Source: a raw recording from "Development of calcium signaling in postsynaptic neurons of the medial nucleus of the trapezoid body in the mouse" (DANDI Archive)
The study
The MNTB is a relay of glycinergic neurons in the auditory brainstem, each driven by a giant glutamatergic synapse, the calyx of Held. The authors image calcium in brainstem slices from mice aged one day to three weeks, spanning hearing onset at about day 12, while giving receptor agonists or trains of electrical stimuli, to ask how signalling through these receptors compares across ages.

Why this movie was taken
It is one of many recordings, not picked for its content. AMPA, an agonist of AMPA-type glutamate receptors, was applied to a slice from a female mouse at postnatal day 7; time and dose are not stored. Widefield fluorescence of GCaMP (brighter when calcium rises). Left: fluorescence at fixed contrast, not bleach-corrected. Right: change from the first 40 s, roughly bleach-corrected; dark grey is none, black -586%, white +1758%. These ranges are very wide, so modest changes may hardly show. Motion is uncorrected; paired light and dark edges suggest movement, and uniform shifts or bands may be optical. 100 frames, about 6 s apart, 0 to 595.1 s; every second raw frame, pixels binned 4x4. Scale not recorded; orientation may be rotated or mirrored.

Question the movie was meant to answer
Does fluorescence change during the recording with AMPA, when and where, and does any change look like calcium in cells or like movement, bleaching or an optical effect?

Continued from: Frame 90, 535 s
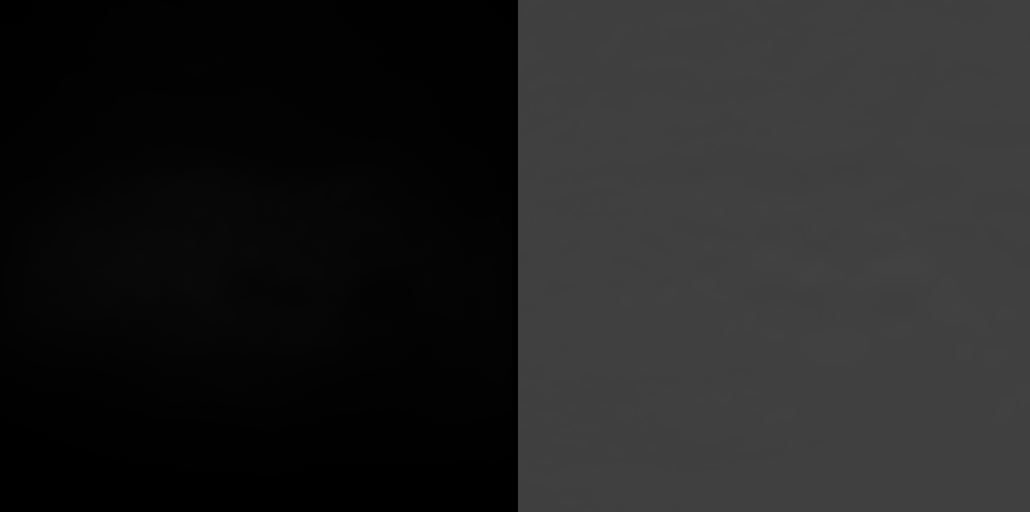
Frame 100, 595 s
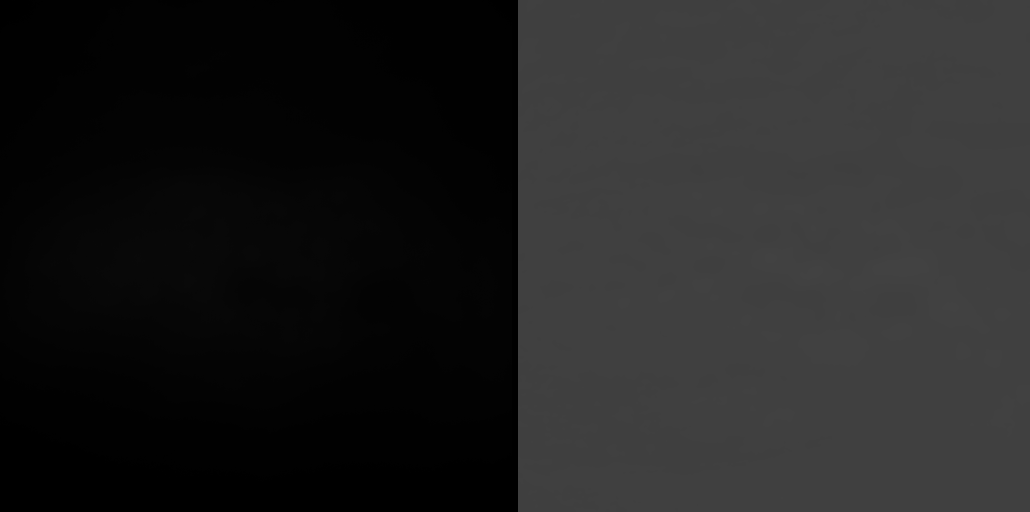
The MNTB neurons end the recording at rest, with no second response to AMPA. From 535 to 595 s their GCaMP glow falls by less than 1%. The mottled darkening at the margins is gone at 541 s, back at 547 s, gone again by 553 s and back at 595 s, so it is flicker in the light or rounding and not cells clearing a load. The somata have drifted by most of their own width since the start, and the lighter patches and darker edge follow from that movement.

Over ten minutes, two changes were abrupt: the corrupted sample at 397 s, and the brightening from 150 s that crossed the field and largely left the nucleus by 186 s. The second is the likely AMPA response, about 15% beside the nucleus but only about 5% within it and less over somata. A sustained rise of several tens of percent in many somata would have been seen, so a large, lasting load is unlikely, although out-of-focus light could dilute it. Desensitisation, calcium extrusion or a brief, weak dose could each keep it small; this movie cannot choose between these.

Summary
MNTB principal neurons are glycinergic relay cells, each normally driven by glutamate from one calyx of Held. Bath AMPA bypasses the calyx: opening AMPA receptors should depolarise the cells and admit calcium through voltage-gated channels and, before hearing onset, through receptors that mostly lack GluA2 (PMC6961283). Pumps, exchangers and mitochondria then clear it.

Here the tissue gave one small, brief response. From 0 to 144 s the change map stayed flat. At 150 s dim tissue beside the nucleus brightened, reaching about 15% by 156 s. The rise entered the labelled band at 162 s, peaked there near 168–174 s at about 5%, weakly reached the far side at 174 s, and had largely left the band by 186 s, while the tissue beside it recovered more slowly, until about 234 s. Soma-sized spots rose less than their surroundings. The somata then crept steadily away from the side that responded first, by most of a soma's width at the end, giving lighter patches in the band and a growing darker strip along its edge. Brilliant straight-edged strips at 397 s were gone by 403 s and were almost certainly corrupted data.

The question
Yes, fluorescence changed, from 150 s to about 186 s in the nucleus and to about 234 s beside it. It is probably calcium driven by AMPA: it crosses the field in order, its size differs between regions, and other AMPA recordings in this dataset also brighten between about 144 and 215 s, with round cells lighting up in some. It is not proven: here it does not outline somata, its front is nearly straight, and without a vehicle control a light or solution effect at the drug switch could contribute. Later patches and edges (264 to 595 s) are mainly movement. One-sample flicker of the margins (487, 535, 547 and 595 s) is light or rounding. The strips at 397 s are a camera or file fault, which also stretched the display range. No set of round somata brightened strongly together, so a large, sustained response of the principal cells is unlikely. AMPA time and dose are unknown.

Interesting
1. Tissue outside the nucleus brightened about three times as much, in percent, as the labelled band, and somata least of all. Glia or neuropil may take up more calcium than principal cells at P7; bath AMPA does raise calcium in olfactory bulb astrocytes (PMC5359673). High resting fluorescence and out-of-focus light could also shrink the percentage over the band, so confidence is moderate. Knowing which cells carry GCaMP, confocal imaging, and AMPA with tetrodotoxin would separate these.

2. The rise in the nucleus lasted only about 24 s at half its height. Desensitisation, extrusion or a brief dose could end it; the movie cannot choose. AMPA with cyclothiazide, which blocks desensitisation, a logged application time, and high potassium as a positive control would. Removing the corrupted frame and rescaling should come first.

3. The somata lay nearly still for 150 s, then began to shift around the time of the response and kept moving. Drift from the changed flow is most likely, but slight swelling of cells loaded with ions could also move tissue; confidence in swelling is low. Registering the raw frames, and repeating with a calcium-insensitive red marker and a vehicle control, would tell.

